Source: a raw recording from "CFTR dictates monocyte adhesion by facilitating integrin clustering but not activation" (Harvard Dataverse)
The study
The authors study how CFTR, the channel mutated in cystic fibrosis, relates to monocyte adhesion and to integrins. The flow-chamber recordings come from three experiment days, with or without the chemokine CCL2 and with 0, 10 or 50 µM CFTR inhibitor.

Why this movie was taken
It is one field of the CCL2, no-inhibitor condition, recorded on 2022-09-08 for comparison with the other conditions. 'Adherence' is the assay name, not a description of each cell. Monocytes (source not recorded for this assay; human blood monocytes are used elsewhere in the study) are in a chamber that the paper describes as coated with P-selectin and ICAM-1. Single panel, transmitted light with DIC-like relief; no fluorescence, and integrins are not labelled. Dark bands at the top or bottom appear to be channel walls. Flow runs right to left (inferred). 512 x 512 px, about 0.97 µm per pixel (inferred); 30 raw frames, 0.1 s apart (inferred), 0 to 2.9 s, with fixed contrast and no registration. No addition during the movie is recorded. Shear stress and time since flow began are unknown; cell density differs between fields.

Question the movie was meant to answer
With CCL2 and no inhibitor, which monocytes stay in place and which move under flow over about 3 s?

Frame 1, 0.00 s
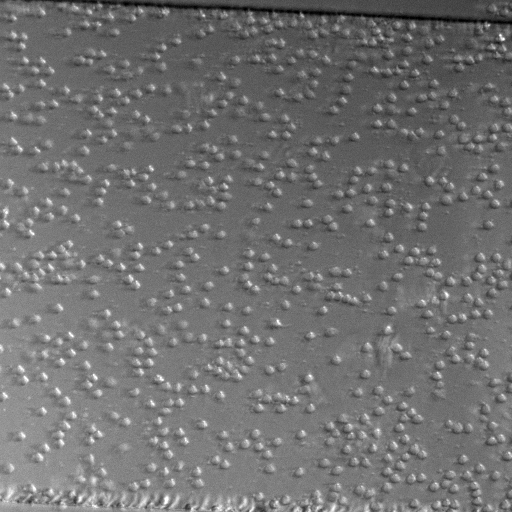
Monocytes have settled across the floor of a flow chamber coated with two endothelial-type ligands, and the assay asks which ones hold against the flow. In leukocytes generally, PSGL-1 on microvilli forms fast, short-lived bonds with P-selectin that slow a cell into rolling. Integrins such as LFA-1 and Mac-1 then bind ICAM-1. Chemokine signalling, here CCL2 probably acting through CCR2, can switch these integrins within seconds from a bent, low-affinity form to an extended, high-affinity one, turning rolling into arrest. CFTR is being tested as a possible influence on that step; this field, with CCL2 and no inhibitor, is a reference for the blocked conditions.

The floor is already heavily populated, so many cells arrived before recording began. Most are compact and rounded, without obvious broad lamellipodia, which suggests early attachment or rolling rather than advanced spreading. Many sit in short rows or small clusters, perhaps because bound cells capture or slow neighbours, though chance settling at this density could do the same. A few softer profiles may be cells above the focal plane or moving ones. Shape alone cannot separate arrested from rolling cells, and integrin state is not visible; only displacement in the coming frames can sort them.

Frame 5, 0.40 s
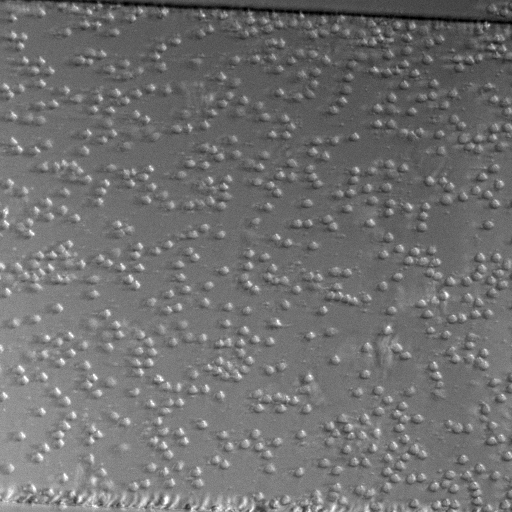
Most monocytes hold their places against the flow while a minority move downstream, so the bonds under most cells are resisting the drag. Nearly all rows and clusters keep their spacing over 0.4 s. One cell at the head of a short column slips about 6 µm downstream while the cells beneath it stay. Its speed, roughly 15 µm/s, fits selectin-supported rolling, probably with PSGL-1–P-selectin bonds breaking behind and forming ahead. The monocyte just beneath the upstream end of a short row creeps about 3.5 µm.

Others move in abrupt steps. A monocyte near the lower wall jumps about 15 µm within the first 0.1 s, then only creeps. One in a loose cluster slides about 16 µm past its neighbours, mostly between 0.2 and 0.3 s, and slows again among them. A small cell beside a pair is gone from its place by 0.4 s. In rolling neutrophils, breakage of a load-bearing membrane tether lets the cell jump forward (PMC4928115); losing a few bonds and forming new ones could explain the two jumps that end in slow creep.

Stationary and moving cells share the same substrate and broadly the same flow, which points to differences in bond number or integrin activation, though uneven coating could contribute. Integrin–ICAM-1 arrest is likely for many stationary cells, but so short a pause could also be slow rolling or transient selectin tethering.

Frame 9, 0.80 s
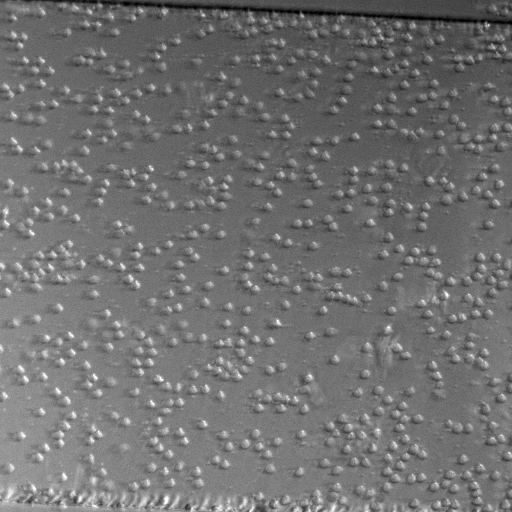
Most monocytes stay anchored through a second 0.4 s interval, so for these cells arrest or very slow rolling is more likely than brief selectin pauses alone. The dense clump and nearly all rows keep their arrangement. The column's head cell has slowed to roughly 3 µm/s, so it may have gained bonds for the moment.

A few others still move. The monocyte just beneath the upstream end of a short row creeps about 2 µm downstream, roughly 5 µm/s, while the row above it holds. That is a fraction of a cell diameter, so probably only a few of its bonds turned over. Another, wedged between two neighbours closer to the lower wall, slips about 4–5 µm, mostly between 0.4 and 0.7 s. Rolling on P-selectin fits, as would integrin bonds slipping before firm arrest.

Another monocyte stays put with a thin process, about 9 µm long, trailing upstream. This could be a membrane tether pulled out by drag, which in rolling leukocytes lowers the force on each bond, but a retraction fibre or debris would look similar. It does not visibly lengthen, so the cell is not being dragged away from its anchor.

Several of the softer profiles stay put too, which weakens the earlier idea that they are moving; they may be attached outside the focal plane.

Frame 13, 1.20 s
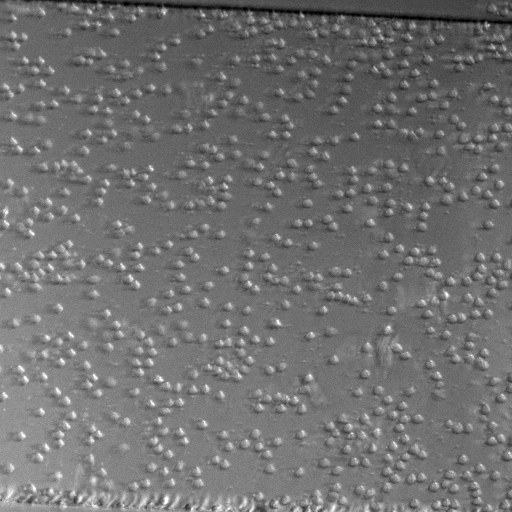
Most monocytes remain fixed against the flow, with a few still rolling slowly. The row and dense clump have now kept their spacing for 1.2 s, strengthening the case for arrest, probably by integrins on ICAM-1.

The monocyte beneath the upstream end of the short row moves another 2 µm or so downstream, at about 5 µm/s. Such sustained creep fits slow rolling, with repeated bond breakage and replacement, better than a single small slip. The head cell of a short column advances about 2 µm while those beneath it hold, and an isolated cell near the lower wall moves about 5 µm. In a small group near the upper wall, one small monocyte slips about 13 µm between 0.9 and 1.1 s and lodges against the next cell downstream, so attached neighbours may catch or merely obstruct a cell whose own bonds have failed. Unbound cells near a wall usually travel much faster under typical shear, so the creeping cells are probably still tethered, likely by P-selectin. None clearly switches from rolling to lasting arrest.

The monocyte with the thin upstream process stays put; this is compatible with a tether but does not identify it.

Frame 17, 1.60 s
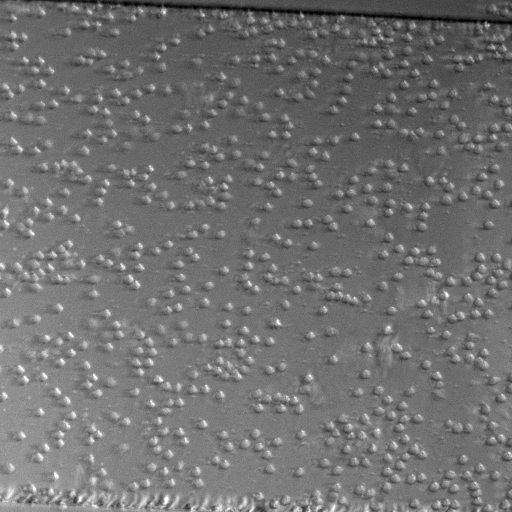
Most monocytes stay bound to the floor, while a few keep rolling downstream in uneven steps. The head cell of the short column advances about 4 µm as the cells beneath it hold. Its speed, roughly 10 µm/s, is faster than in the last interval but slower than at the start. Rolling on few bonds is typically this jerky, because each breakage or replacement markedly changes the load. The monocyte beneath the short row creeps another 2–3 µm and the isolated one near the lower wall about 3 µm, so neither has arrested.

One monocyte of a close pair lets go. It had already crept about 5 µm since the start, so it was never firmly arrested. At 1.3 s only a faint, smeared profile remains at its place, at 1.4 s another lies nearly 20 µm downstream, and by 1.5 s that too is gone. The smearing fits motion during the exposure, as its last load-bearing bonds fail. Its partner stays within about half a micrometre, so losing a neighbour neither freed it nor visibly relaxed its own attachments. Two touching cells in nearly the same flow can therefore differ widely in how strongly they are held.

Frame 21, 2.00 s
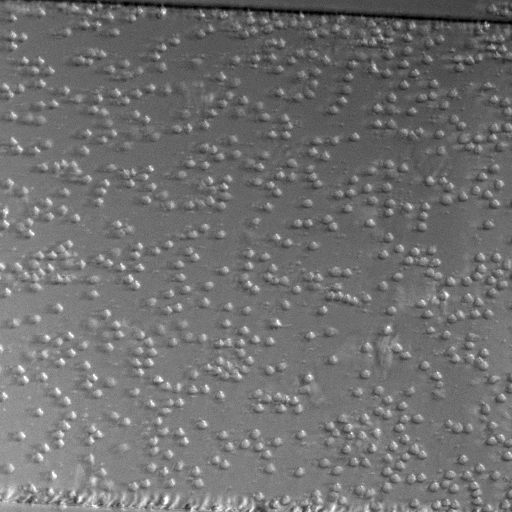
Most monocytes remain anchored for another 0.4 s, while the rolling minority changes speed cell by cell rather than together. The head cell of the short column advances only about 1.5 µm, or roughly 4 µm/s, against about 10 µm/s in the last interval, while the cells beneath it hold. The isolated monocyte near the lower wall also advances less, about 2 µm. Others speed up: the cell that had slid within its loose cluster moves another 4 µm and comes up against a neighbour, and the small monocyte in the group near the upper wall slips about 8 µm past the cell that had stopped it.

Under steady flow, opposite changes in different cells point to turnover of each cell's own few bonds rather than a change in flow. For the slowing cells, more bonds may now share the drag, or last longer. Extra P-selectin bonds alone could do this. CCL2-primed integrins beginning to grip ICAM-1 could do it too, since in other leukocytes partly activated LFA-1 supports slow rolling. The head cell has slowed and sped up before, so this may be another pause rather than the start of arrest.

The dense clump and the rows show no clear losses. The population therefore looks stably attached on this timescale, with bond turnover visible in only a few cells.

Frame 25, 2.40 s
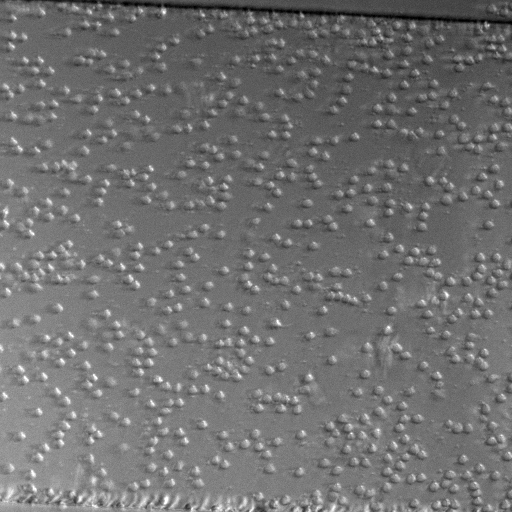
Most monocytes stay bound, but several weak attachments give way within 0.4 s, all in cells that had been moving already or that slip before they go. One cell of a close pair leaves between 2.2 and 2.3 s while its partner stays; it had crept about 11 µm since the start, so it was rolling slowly rather than firmly arrested. By 2.4 s a new cell sits nearly 50 µm downstream, at the upstream end of a short row. This may be the same cell, released and recaptured, although its path is barely visible. If so, it covered that distance at several hundred µm/s, far faster than the rolling cells, which suggests that nearly all its bonds had broken.

In a small cluster farther downstream, one cell slips roughly 8–10 µm and squeezes between two neighbours by 2.4 s, so it changes place within the cluster rather than leaving it. The isolated monocyte near the lower wall, if correctly matched, jumps about 20 µm between 2.2 and 2.4 s and is then held again, so its earlier slowing was a pause rather than the start of arrest. Loss of the last few P-selectin bonds, without enough integrin–ICAM-1 support, would probably explain the abrupt steps, and fresh bonds their sudden ends.

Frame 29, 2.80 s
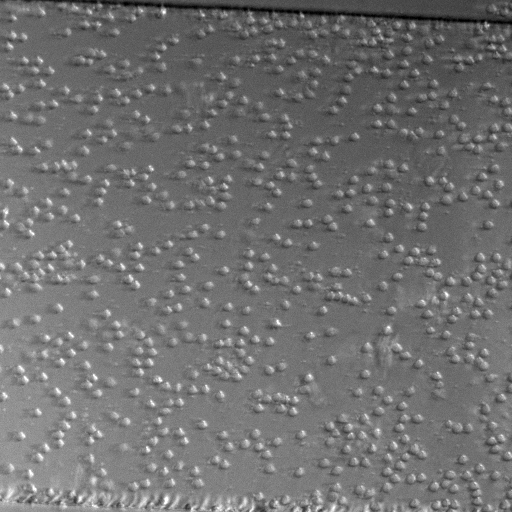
Most monocytes stay anchored, while the weakly held minority both creeps and lets go. The column's head cell, now standing clear of its column, moves about 5 µm downstream, mostly between 2.5 and 2.7 s. The one beneath the upstream end of the short row covers a similar distance, about 12 µm/s, while the row above holds. Both travel less than a cell diameter, so bonds are probably breaking at the rear and being replaced before the cell is swept away. They have crept on and off since early in the movie without arresting. Any CCL2-triggered integrin activation in them is therefore either insufficient for firm arrest or limited to slow rolling; P-selectin bonds alone could also explain it.

Two other holds end. The cell that had slid through its loose cluster and pressed against a neighbour is gone by 2.5 s. The cell newly caught at the upstream end of a row leaves between 2.6 and 2.7 s, after only about 0.3 s, too brief to suggest firm integrin arrest and more like a transient selectin tether or a collision with the row. The dense clump keeps its arrangement, consistent with integrin–ICAM-1 arrest, though a 3 s movie cannot exclude long-lived tethers.

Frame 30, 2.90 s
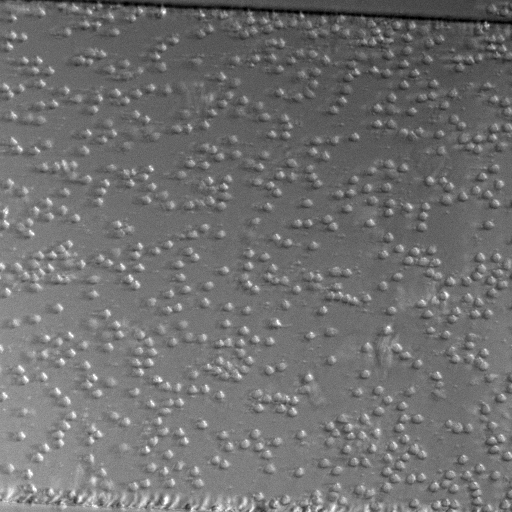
Nearly all monocytes keep their bonds through the last 0.1 s, but one isolated cell with no attached neighbour lets go. It was compact and in focus at 2.8 s. At 2.9 s its place is empty, and a soft, smeared profile lies about 12 µm downstream, most likely the same cell. That averages roughly 120 µm/s, about ten times the creeping speed. Its last load-bearing bonds, perhaps a few P-selectin tethers, have probably broken together. The softness suggests motion during the exposure or a slight rise off the floor; a different cell arriving is less likely but possible. Recapture cannot be judged because the movie ends here.

The rows, paired columns and dense clump hold. Over 2.9 s, most monocytes therefore resist flow, a few creep, and a few detach abruptly. Firm integrin–ICAM-1 arrest probably explains much of the stationary majority, but CCL2's contribution can only be judged against the other conditions.

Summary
Monocytes in this chamber resist flow through bonds to the coated floor. From other work, PSGL-1–P-selectin bonds support tethering and rolling, while chemokine-activated integrins bind ICAM-1 and produce arrest; work by the same group reports that CFTR is needed for integrins to cluster rather than to become activated (PMC13685610). Neither bonds nor integrin state is visible here; only displacement is.

The floor was already crowded at 0 s, and about 96% of the monocytes, including nearly all rows and the dense clump, stayed within about 1 µm of their places to 2.9 s. A minority crept unevenly. The head cell of the short column moved about 21 µm in 2.9 s, and the cell beneath the short row about 17 µm. Both kept breaking and replacing attachments without clearly arresting.

Other attachments failed abruptly. A small cell was lost from beside a pair by 0.4 s, one member of another pair between 1.3 and 1.5 s, and one of the first pair by 2.3 s. A cell that had slid through its loose cluster was gone by 2.5 s, and an isolated cell probably let go at 2.9 s. Adhesion was therefore stable for most cells, but bond lifetimes differed widely under a shared flow. Integrin–ICAM-1 arrest probably explains much of the stable majority.

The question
The movie answers the question largely. Most monocytes stay in place. Movers, roughly 20 of almost 600 cells, include the column's head cell, the cell beneath the short row and the isolated cell near the lower wall, which jumped about 15 µm in the first 0.1 s and about 20 µm between 2.2 and 2.4 s. A few cells left altogether. In one sparser field without CCL2 from the same day, about half of roughly 40 cells moved over the same time, which fits a role for CCL2 but is only one field.

It does not show which molecules hold the cells. Three seconds cannot separate firm arrest from long-lived tethers, and P-selectin alone can locally activate integrins in neutrophils (PMC9692129). The effect of CFTR needs the inhibitor fields.

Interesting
1. Several cells that let go had crept first: the pair member lost by 1.5 s about 5 µm, the pair member lost by 2.3 s about 11 µm, and the isolated cell about 5 µm by 2.8 s, while most cells did not move. Very slow creep could signal too few lasting bonds before failure. I am confident of the creep, less of the link. Test: track many cells and ask whether creep predicts release, with and without ICAM-1 blockade.

2. One small monocyte moved nearly 40 µm through a group near the upper wall between 0.9 and 2.9 s, stopping and slipping past successive neighbours. Others lodged against neighbours too. Attached cells may catch it through cell–cell selectin bonds, or merely obstruct it. Confidence is high for the path, low for the cause. Test: block L-selectin or PSGL-1, and compare cell densities.

3. The cell released from a close pair by 2.3 s probably reappeared nearly 50 µm downstream at a row's end at 2.4 s, but was gone again by 2.7 s. Recapture may therefore be brief and selectin-based, possibly helped by bound neighbours. Confidence is low for identity, high for the brief stay. Test: faster imaging at several cell densities, with P-selectin or PSGL-1 blocked.

